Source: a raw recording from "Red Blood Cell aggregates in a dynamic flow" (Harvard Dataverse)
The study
The authors film human red blood cells in their own plasma, sheared by a co-flowing second fluid in a microchannel, and detect aggregates automatically by size. The collection covers two samples (#6 at 23 °C, #11 at 37 °C, so sample and temperature are confounded), three hematocrits and five flow rates, one recording each.

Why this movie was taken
It is the sample #6 recording at 5% hematocrit, 35 µL/hr, 23 °C (listed shear rate 37.4/s). Transmitted light, 20X, one panel cropped to the blood layer; entraining fluid above, wall below and right-to-left flow are inferred. Only the processed video exists. The tint is not a stain or an identity: it codes detected size in each frame, blue small, green medium, red large (order inferred, limits unknown). Small black circles appear to mark centroids. Touching or overlapping cells may be tinted as one object, so a colour change need not mean binding or break-up. About 0.46 µm/pixel (inferred). 60 frames, 0 to 7.4 s, 0.125 s apart, subsampled from 160 frames/s; cells move more than their own diameter between frames, so individuals may not be trackable. Motionless specks are probably dirt. Time since flow onset is unknown; no stimulus is recorded.

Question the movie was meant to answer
What sizes of cells and aggregates are detected under this flow condition, and where in the layer do they travel?

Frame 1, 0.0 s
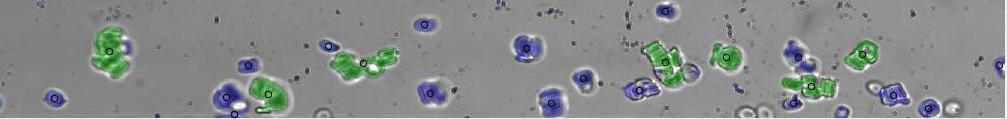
Human red cells suspended in their own plasma are caught here between sticking together and being pulled apart. Each is a flexible, haemoglobin-filled disc, normally about 8 µm across, whose charged, sialic-acid-rich coat repels its neighbours. Plasma proteins, chiefly fibrinogen, overcome that repulsion by bridging membranes or by depletion from the gap between them, so discs stack face to face into rouleaux. The attraction is weak and reversible: shear brings cells into collision but also peels and slides them apart. The experiment asks which sizes survive at about 37/s, where other work generally finds rouleaux reduced but not abolished, and at 5% hematocrit, where encounters are relatively few.

At this moment the population is mostly dispersed but not fully: small-class objects outnumber medium ones, and none falls in the large class. Several medium objects span roughly 15–30 µm with blocky, stepped outlines, suggesting short, irregular stacks, although overlapping cells could look similar. Some small-class objects also look composite, so "small" need not mean single. Medium objects lie through the middle and wall side of the layer, while only sparse small objects approach the inferred entraining-fluid edge. One frame cannot show whether that distribution persists or whether any cluster is forming or breaking.

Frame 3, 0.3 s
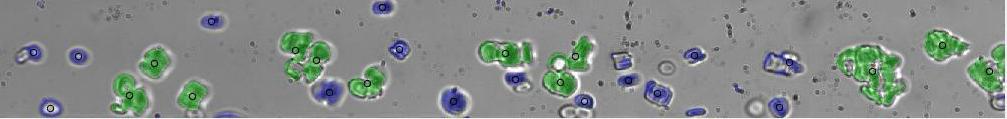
The layer is carrying cells past at different speeds, and this velocity gradient is what both brings cells into contact and loads the bonds between them. Two isolated small-class cells on the inferred entraining-fluid side can be followed, covering roughly 65 and 48 µm per 0.125 s, whereas a small-class object near the wall covers only about 23 µm, all in the expected right-to-left direction (distances rest on the inferred scale). Both fast cells stay solitary, having few close neighbours to meet.

The biggest cluster so far, about 30 µm across and near 460 µm² in area, has only just entered from upstream. Its lobed, branched outline could be several short rouleaux joined irregularly or two groups crossing at different depths, and one appearance cannot separate these. More medium objects are present now, but arrivals and split or merged outlines could account for that; it does not show net aggregation. Clusters still avoid the entraining-fluid edge. Some pale, ring-like objects, probably single cells at other depths, go untinted, so singles may be undercounted.

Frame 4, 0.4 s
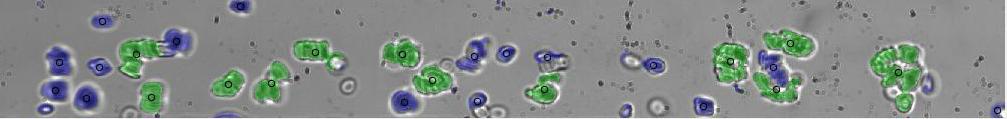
Face-to-face adhesion is surviving this shear, at least in some cells: mid-layer, one object about 15 µm long shows parallel bands 2–3 µm apart, close to the thickness of a red cell seen edge-on, as expected of a short rouleau. It is probably the sharp, banded object that lay near the upstream end at 0.3 s, having covered about 106 µm, far more than its neighbours. Only part of it is tinted, and as small class, so the size code can under-report a real stack. It nearly touches a medium object on its wall side, but contact alone does not show binding.

The two solitary cells near the inferred entraining fluid again cover about 64 and 50 µm without drifting sideways, so that edge is moving steadily. The earlier branched cluster is probably now a square medium cluster, about 64 µm on, and a group of one medium and one small object trailing at about 43 µm. Their summed area is close to the branched cluster's, so two clusters passing at unequal depths explain the separation without rupture. Another lobed cluster, about 30 µm across, is near the upstream end. Nothing reaches large class, and clusters still keep to the middle and wall side.

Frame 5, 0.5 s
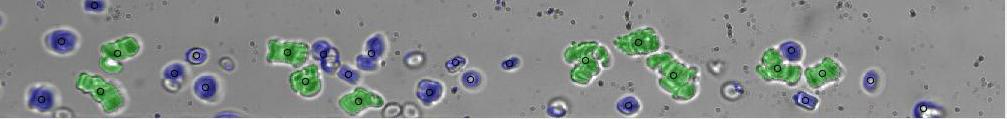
Adhesion inside a short rouleau is holding in some of the fastest flow seen so far. The sharp, partly tinted mid-layer stack is very probably the banded object of 0.4 s, having covered another 103 µm or so; its bands now look only about 1.5 µm apart, as a tilted stack or optical fringes would show, and it overlaps a box-shaped small object. At about 830 µm/s and some 27 µm from the wall, if the panel's lower edge is the wall, it implies a gradient near 30/s, close to the listed 37/s.

The slower neighbours need not contradict that value. In this device the listed rate is the slope at mid-depth of a channel about 60 µm deep (PMC6053157), and cells above or below that plane move more slowly at the same distance from the wall.

Medium clusters still ride in the middle and wall side, several within a cell width or two of each other, while the lone cell at the inferred entraining-fluid edge covers another 67 µm or so. Nothing reaches the large class, and the slight drop in medium objects is no more than arrivals and departures could cause.

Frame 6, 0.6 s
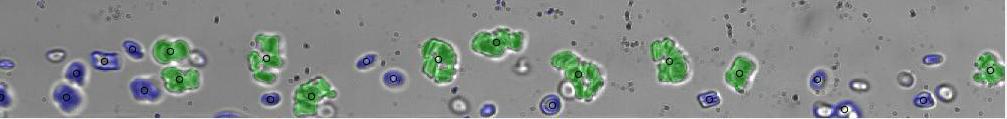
The shear is separating neighbouring clusters without visibly dismantling them. Two medium clusters that almost touched at 0.5 s have probable matches here by outline and order: the one nearer the inferred entraining fluid advances about 65 µm, its wall-side neighbour about 44 µm, so the gap widens by roughly 20 µm. Each keeps its general elongated form, so adhesion within each probably holds, while the pair was probably passing at different heights or depths rather than bound.

Toward the downstream end, a small-class object about 13 by 8 µm has straight sides and a flat end. It is very probably the banded stack again, another 103 µm on, so this short rouleau has now crossed about 310 µm in 0.375 s and kept its form while its tint and outline changed. It moves well over twice as fast as the wall-side cluster, too large a difference for their heights alone, so the two probably ride at unequal depths.

Medium objects remain at about ten and none reaches large class, so there is no evidence of net aggregation or break-up.

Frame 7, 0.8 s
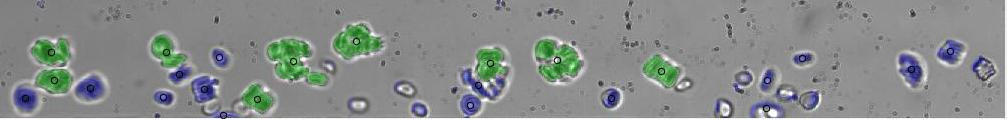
Near-wall cells continue to lag behind many deeper in the layer. The best match mid-layer, a cluster with a trailing projection, keeps that shape while advancing about 64 µm, so its adhesion probably holds. Near the wall, a medium cluster and a small-class object each probably cover only about 25 µm. Height and depth both shape these speeds, so they do not give the mid-depth shear rate directly.

One mid-layer cluster now carries a side appendage about 8 by 5 µm. It is very probably not part of the cluster: a small-class object already lay downstream, and it has advanced only about 35 µm, as in the interval before, while the cluster has come up from upstream at about 65 µm. The two now overlap and are counted as one medium object, a passing encounter rather than capture.

The branched group beside the wall may reappear as a medium object touching a partly tinted small one; that could be altered segmentation rather than rupture. Nine medium objects and no large ones leave the overall balance unchanged.

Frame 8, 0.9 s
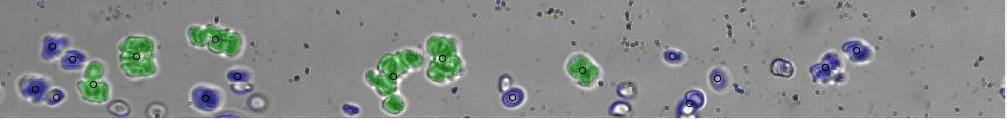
A cluster of adherent cells and a slower passer-by now look like one curved chain, about 28 µm long, at mid-layer and reaching toward the wall. The chain consists of lobes 6–8 µm across, roughly one red cell each, and at least two meet along a straight seam. Flattened contact like that is expected when plasma proteins draw membranes together, although overlap in depth could also draw a line.

The rounded lobe nearest the wall is probably not bound to the rest. It matches the small round object that lay just below the medium-plus-small group at 0.8 s: that object has advanced about 36 µm, close to its previous 38 µm, whereas the group has covered about 43 µm. So part of the chain's bend is overlap, and its detection as one object reflects altered segmentation rather than fresh capture.

A two-lobed cluster just upstream lies only 2–3 µm away, too close to exclude contact out of focus, but with no visible bridge. Medium objects fall from nine to six, yet the upstream end is nearly empty and matching is ambiguous, so this is not evidence of disaggregation. None reaches large class.

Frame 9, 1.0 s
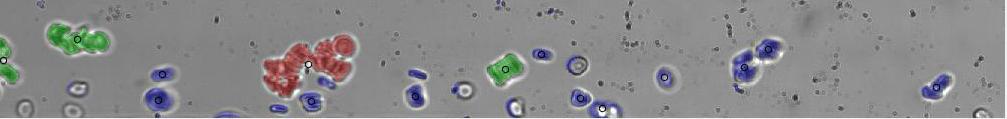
Shear has brought two neighbouring clusters into apparent contact. The curved chain and the two-lobed cluster behind it are very probably the arch now detected as the movie's first large-class object, about 44 µm long: their combined span is little changed after about 47 µm of travel. The two-lobed cluster sat slightly farther from the wall, in faster flow, so it would be expected to overtake the chain. The earlier gap is now crossed by a narrow neck.

If their membranes touch there, plasma proteins could start to bind them, but overlap in depth would look similar; only continued travel together would argue for adhesion. Fine striations fit stacked discs, though fringes could contribute. The small round object beneath the arch is very probably the chain's former wall-side lobe, now free: it has advanced its usual 37 µm or so while the rest went ahead, so that contact was passing overlap.

Among the sparse arrivals upstream, a small-class pair closes by about 3 µm, its faster member again farther from the wall. The fall to three medium objects largely reflects the merger and departures, not disaggregation.

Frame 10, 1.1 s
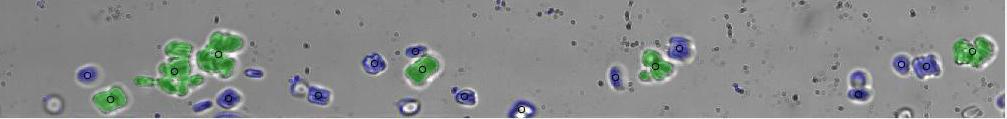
The encounter that produced the large-class arch has not yet proved to be lasting adhesion. The arch's probable successors are two medium clusters, advanced roughly 50–55 µm in much the same arrangement, but clear plasma 2–3 µm wide now separates them where the neck was. So the neck was probably overlap in depth or a brief touch too weak to hold. Each part remains a compact, lobed group, and the downstream one still shows parallel striations fitting stacked discs, so adhesion within each is apparently outlasting the contact between them. A thin arm on the downstream cluster is probably not part of it: a single cell seen edge-on, which lay beneath the arch at 1.0 s and covers about 85 µm per 0.125 s, would now be there.

The small-class pair that was closing appears to reach here with both members about 40 µm farther on and their spacing unchanged. Travel together across the gradient would be expected of bound cells, though one interval is thin evidence. Its wall-side member changes to medium without clear added cells. Upstream arrivals help restore six medium objects; none is large.

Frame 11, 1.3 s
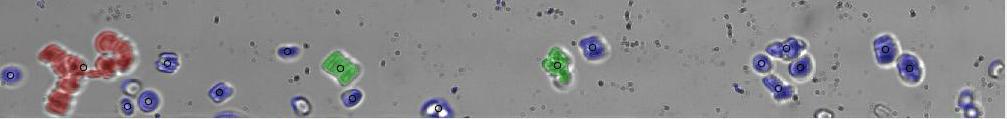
Cells riding at different depths are overlapping again and are counted as one large-class object, about 43 µm long. The two medium clusters separated by plasma at 1.1 s are probably its main parts, having advanced roughly 45–50 µm with little change in combined span, so they may be loosely tethered or simply moving alike. The thin bridge between them is weak evidence of binding: an edge-on cell that trailed them at 1.1 s, covering about 75 µm per 0.125 s, should now lie exactly there. The banded wall-side end is very probably the slow, box-shaped cluster that lay just downstream, which has covered its usual 22 µm and been reached from behind.

Farther upstream, four small-class objects crowd within a few micrometres. Their probable advances differ widely, about 86, 65, 58 and 37 µm, as expected if they meet only in projection. The small-class pair that kept its spacing at 1.1 s has opened from about 14 to 18 µm, its wall-side member now the faster, which argues against a bond.

Only two medium objects remain, largely through regrouping and departures. Near the wall, one object covers about 22 µm and another about 40 µm, so depth matters there too.

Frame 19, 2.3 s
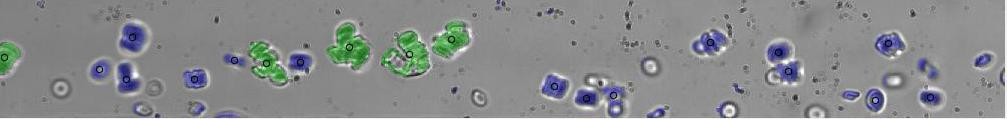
Clusters are being delivered to this stretch of the layer faster than there is evidence of them forming here. The large-class object had mostly crossed the downstream edge by the next frame, where the slow box-shaped cluster lay clear of the rest, so its wall-side end had been overlap; binding of the other parts was not tested, and no large object has returned. The crowd of four small objects dispersed at four different speeds, about 83, 65, 57 and 37 µm per 0.125 s, so it was a passing encounter in projection. A group of medium clusters then entered upstream; four medium objects now occupy about 85 µm of the middle and outer layer.

Adhesion within at least one compact stack lasted: the box-shaped medium object, about 17 by 12 µm, changed orientation but kept its form until exit, consistent with tumbling as a unit.

It advanced about 38 µm per interval, no faster than a near-wall cell at 39 µm, whereas a small box-shaped object at similar height covered 50 µm. Speed therefore varies with depth as well as with distance from the wall.

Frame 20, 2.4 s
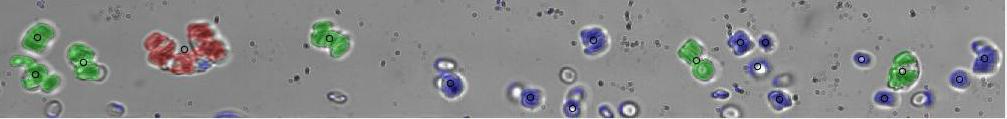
Red cells already travelling together, and clusters overlapping in passing, account for this rise in size class, so it is not clear evidence of new aggregation. Near the downstream edge, three small-class objects probably reappear as two medium ones after advancing about 37–43 µm: the box-shaped one stays separate but is now tilted, while the wall-side two are joined. Farther upstream, a touching small pair is probably the new medium object of a square stack and a rounded cell, about 40 µm on. Close approach, tumbling or altered segmentation could each produce these changes.

A large-class object has also returned, an arch of lobed clusters about 39 µm across and near 490 µm² in area. It is probably a passing overlap. The two middle clusters of the group seen at 2.3 s together had about 520 µm², and the arch can be laid out from them as parts advancing at different rates, about 64, 87 and 100 µm, with the sharpest and fastest now along its wall side. The match is not certain, and a real contact among some parts is not excluded. Whether its parts keep travelling together is the next test.

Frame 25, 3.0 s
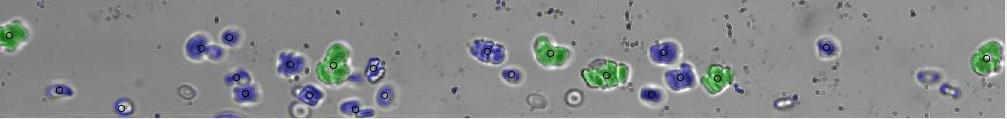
Velocity differences are bringing cells together here, while adhesion inside one small cluster appears to hold. The best-followed cluster, mid-layer and about 18–20 µm across, covers roughly 260 µm in 0.6 s and keeps its paired lobes in much the same arrangement, although it is once detected as two small pieces. Such persistence favours binding over chance overlap, because cells at unequal depths should drift apart.

Farther from the wall, a box-shaped cluster probably overtakes a rounded neighbour, advancing about 68 against 53 µm per interval. Their centres close from roughly 68 to 20 µm, then join as one two-lobed medium object that reaches the downstream edge. Because both travel at similar heights, their speeds probably differ with depth, so this may be passing overlap rather than capture.

The large arch did not last one more interval: by 2.5 s only a three-part medium object of about 250 µm², half its area, remained where its slowest part should be. The faster parts had probably run on past the downstream edge, as overlap would predict, though folding of one aggregate is not fully excluded. Six medium objects and no large ones now remain, giving no evidence of net aggregation.

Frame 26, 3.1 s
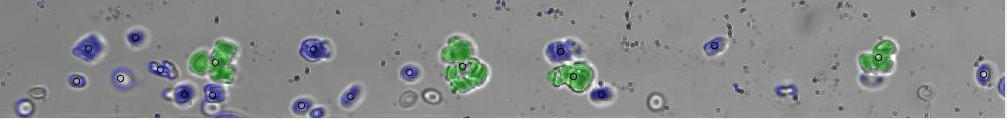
Cells at different depths appear to be sliding past one another, which can bring clusters together without binding them. The two neighbouring mid-layer medium clusters are now detected as one medium object. The upstream, wall-side cluster probably advanced about 64 µm against 41 µm for the other, closing their centres from about 28 to 12 µm. Because the member nearer the wall was the faster, the lateral gradient does not explain this catch-up; a difference in depth would, favouring overlap over capture.

Pale, ring-like cells beside the wall support this: several matches cover about 58–68 µm, while a darker, tinted small-class cell at similar height covers only about 23 µm. The pale cells are therefore probably nearer mid-depth, where flow is fastest and the image sharpest, and near-wall lag is not a property of distance from the wall alone.

Just upstream, the touching small and medium clusters probably became one medium object, again possibly overlap. Medium objects fall from six to four through one exit and one merger; none is large, and no break-up is evident.

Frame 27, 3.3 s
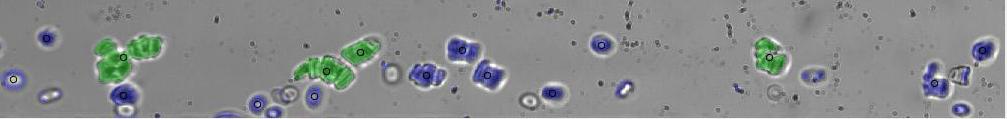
Velocity differences are carrying overlapping clusters past one another, which strengthens the reading of the mid-layer merger as a passing overlap rather than capture. Its likely parts are now two separate medium clusters: the wall-side one advanced about 63 µm and the other about 45 µm, close to their unequal speeds before, so the former trailing cluster now leads. Bound cells should have turned or travelled together instead. Both successors keep striated, lobed forms consistent with short rouleaux, so adhesion within each probably outlasts the encounter.

Just upstream, the other merged medium object may have become two small-class clusters, advanced about 67 and 39 µm. A similar depth-related separation could explain this, though the match is weaker and rupture is not excluded. Near the downstream edge, a fast small cluster probably caught up with a medium one and now counts as part of it. Four medium objects and no large ones remain: regrouping, without evidence of net aggregation.

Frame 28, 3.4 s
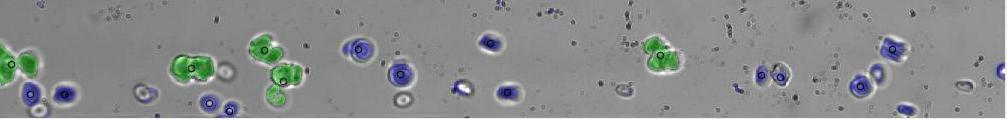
Clusters that overlapped a moment ago keep drawing apart at the speeds they held before, so the mid-layer merger now looks very probably like a passing at unequal depths. Its wall-side cluster advances about 62 µm and its partner 44 µm, widening their separation from about 16 to 33 µm. The weaker match upstream gains support: its two small clusters probably cover about 66 and 40 µm, repeating their earlier speeds, so rupture is less likely there.

The faster of those two is now counted as medium, apparently including a ring-like cell on its wall side, possibly a slow near-wall cell it has reached; overlap could explain that.

Two box-shaped small clusters probably reappear as rounded, concentric forms. Short rouleaux tumbling from side-on to end-on would look like this, hiding their stacked cells behind one disc's outline, though matching is imperfect. Five medium objects and no large ones give no evidence of net aggregation.

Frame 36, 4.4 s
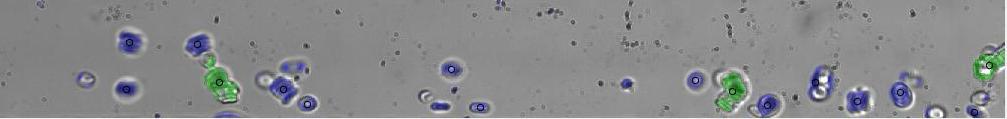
Short rouleaux are tumbling as intact units, and their detected size class changes with their orientation. One concentric cluster from 3.4 s turns side-on as a blocky, striated medium object, then round again by 3.9 s, moving a steady 38–40 µm per 0.125 s. That supports the tumbling reading and shows that small-to-medium changes need not mean added cells.

A three-lobed cluster also holds together, crossing about 250 µm in 0.6 s before leaving, which favours real adhesion. By contrast, a medium object formed mid-layer at 4.0 s is probably a passing overlap: a cluster covering about 58 µm per interval catches one covering about 50 µm, then leads it by roughly 17 µm as two small objects. It now seems to overlap other cells, counted as medium; one of them, a pale single cell, has just arrived at about 97 µm per interval and simply lies across the group.

Two box-shaped small clusters at similar height keep distinct speeds, about 45 and 60 µm, so depth differences probably drive these encounters. One solitary small-class object crossed at the entraining-fluid edge from 3.5 to 4.1 s, at about 67 µm per interval, with no cluster near it. Three medium objects and no large ones remain: turnover, without evidence of net aggregation.

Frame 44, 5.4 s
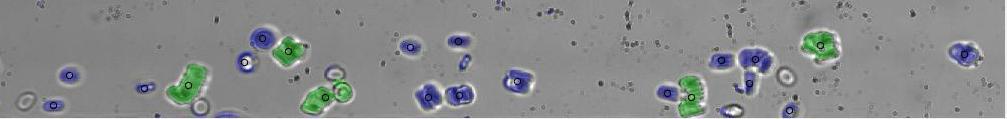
Adhesion within short rouleaux is outlasting repeated encounters with other cells. The mid-layer medium cluster near the middle of the field at 4.4 s probably becomes the curved cluster now nearest the downstream end, covering about 250 µm at a steady 31 µm per 0.125 s and staying banded and compact. At 4.5 s it looked three-armed, probably because a faster cluster overlapped it; a banded box-shaped cluster at about 57 µm per interval then passed it, and neither captured it.

Farther from the wall, a box-shaped cluster (about 62 µm per interval) overtakes a single cell (about 38 µm), counts as medium at 5.0 s, then leads it. A neighbouring stack alternates blocky and concentric outlines while advancing about 45 µm, as a tumbling rouleau would. Such different speeds at similar heights support unequal depths.

One box-shaped cluster crosses at about 75 µm per interval and holds together while changing between small and medium class, again as tumbling would produce. Five medium objects and no large ones reflect arrivals, overlap and tumbling, not clear aggregation.

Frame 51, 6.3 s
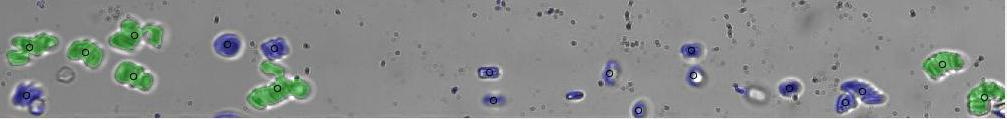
Clusters are sorting by speed: groups at unequal depths pile up, then part without binding. At 6.0 s an upright mid-layer pile about 30 µm tall probably held three parts: a slow wall-side cluster (about 27 µm per 0.125 s), a faster one (about 58 µm) and a sharply banded stack (about 98 µm). By 6.1 s they had separated in that order, as overlap predicts and firm adhesion does not.

Adhesion within short stacks apparently persists. A lobed outer cluster covers about 310 µm at a steady 45 µm per interval, while a small cluster keeps about 57 µm as its outline changes between round and blocky, consistent with tumbling.

Another banded stack probably covers about 88 µm per interval. Both fast stacks look sharp, as cells near mid-depth and close to focus should. The fastest, some 25 µm from the wall if the panel's edge is the wall, implies a gradient near 30/s, close to the listed mid-depth value, so short rouleaux are surviving there.

Seven medium objects and no large ones remain. An arm on the slow cluster follows it for one interval, too briefly to establish capture.

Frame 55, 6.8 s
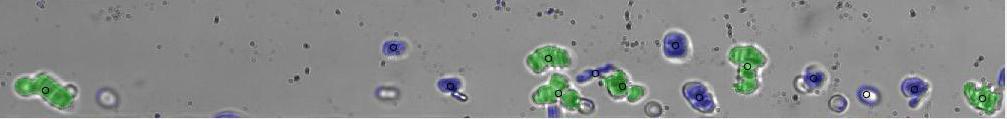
Shear is turning adherent clusters over without visibly dismantling them. The slow wall-side cluster advances a steady 26 µm or so per 0.125 s while its long axis probably swings through about 145°, the end away from the wall tipping downstream, as faster flow there would drive. Its former arm was probably a separate cell: it leaves at about 34 µm per interval, correcting any suggestion of capture.

Farther from the wall, a banded curved stack keeps about 45 µm per interval while going from medium to small and round, then back to medium and curved. This is the clearest case yet of tumbling changing detected size without cell exchange. Two neighbouring small clusters become one medium object and travel together at 34 µm for 0.5 s, favouring adhesion missed by the earlier segmentation.

By contrast, an X-shaped group probably parts into clusters moving 45 and 33 µm, a passing overlap. Six medium objects and no large ones remain.

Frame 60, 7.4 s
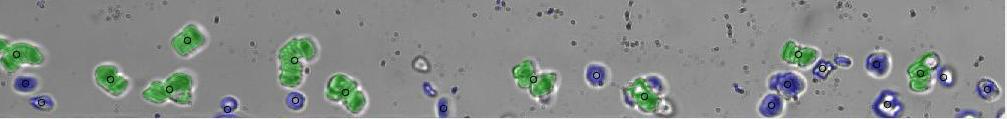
Short rouleaux are staying bound as they tumble and pass one another. The cluster farthest from the wall covers about 225 µm at a steady 45 µm per 0.125 s, turning from rounded to banded and back, then to a side-on block; it is now medium without visibly gaining cells. A banded, curved chain nearer mid-layer travels about 205 µm in 0.6 s without breaking, which favours real adhesion.

Contacts between clusters are less durable. That chain (about 41 µm per interval) merges at 7.1 s with a slower wall-side cluster (about 33 µm), then leads it. A box-shaped stack (about 47 µm) similarly overtakes a lobed cluster (about 35 µm) after counting with it as one object. Both fit passing at unequal depths.

Medium objects rise from six to ten through one exit, two upstream entries and probably three reclassifications. No large objects remain, and clusters still keep off the entraining-fluid edge: small stacks survive, but net aggregation is unproven.

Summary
Plasma proteins hold red cells together weakly, face to face, while shear turns stacks over and carries groups past one another. From 0.0 s the population is mostly small objects, with medium clusters of roughly 15–30 µm, many already formed when they enter. Adhesion within groups is best supported by banded stacks that keep their form while crossing about 310 µm at roughly 830 µm/s (0.3–0.6 s), and by clusters keeping theirs over 200–310 µm of slower travel (3.0, 5.4, 6.3, 7.4 s).

Contacts between groups last less well. Most joined outlines that could be followed come apart into members moving at different speeds: an appendage at 0.8 s, a chain's end lobe at 0.9 s, part of the large object at 1.3 s, the four-object crowd at 1.3 s, and encounters at 3.1–3.4, 6.0–6.3 and 7.1–7.4 s. The large arch of 2.4 s has lost half its area one interval later, probably because its faster parts ran ahead. The two main parts of the 1.0–1.3 s arch did travel together, so a loose tether there is not excluded. Tumbling changes detected size without evident cell exchange (4.4, 6.8 s). Neither net aggregation nor clear rupture is shown.

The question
Largely yes, for detected size. Across all 60 frames small objects far outnumber medium ones, which vary from one (4.1 s) to twelve (0.4 s), yet medium objects hold about 46% of the tinted area. By their areas, small ends and medium begins near 130 µm², two to three cell faces, and large begins near 500 µm². Large objects, 39–44 µm long, appear only at 1.0, 1.3 and 2.4 s, and overlap probably inflates at least the last two. In this device average aggregate areas at 5% hematocrit were about 100–550 µm² and depended little on shear rate (PMC6053157). Medium and large clusters always have their centres at least 16 µm from the outer panel edge; that edge carries only solitary small objects (0.0–0.5 and 3.5–4.1 s). Many pale cells near the wall go untinted, so singles are undercounted. Class is not cell number: tumbling, overlap and segmentation all shift it. This single recording cannot show the effect of flow, hematocrit or temperature.

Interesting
1. Short stacks alternate between blocky, banded and round outlines (4.4, 5.4, 6.8 s). They probably tumble as bound units, so projected area misjudges cell number. I am fairly confident. Full-rate tracking with two-angle or holographic imaging would test it.

2. Clusters often meet and part without capture. Most probably differ in depth: the channel is about 60 µm deep, and its makers also report overlap of aggregates in different planes (PMC6053157). Alternatively, contact is too brief for plasma proteins to hold them. Depth is the likelier cause, with good confidence. Depth-resolved imaging would identify true collisions; varying fibrinogen would then test capture.

3. Speed probably reports depth. Sharp, pale stacks covering 94–106 µm per 0.125 s, some 25 µm from the wall, imply about 30/s, near the listed mid-depth 37/s, while darker, blurred neighbours move at half that. A slow wall-side cluster turns about 145° in 0.5 s (6.3–6.8 s), suggesting only 10–12/s in the image plane there. That need not mean a lighter load on its bonds, because cells away from mid-depth also feel shear along the viewing axis, which this view cannot show. Confidence is moderate. Tracer beads at known depths would test it.

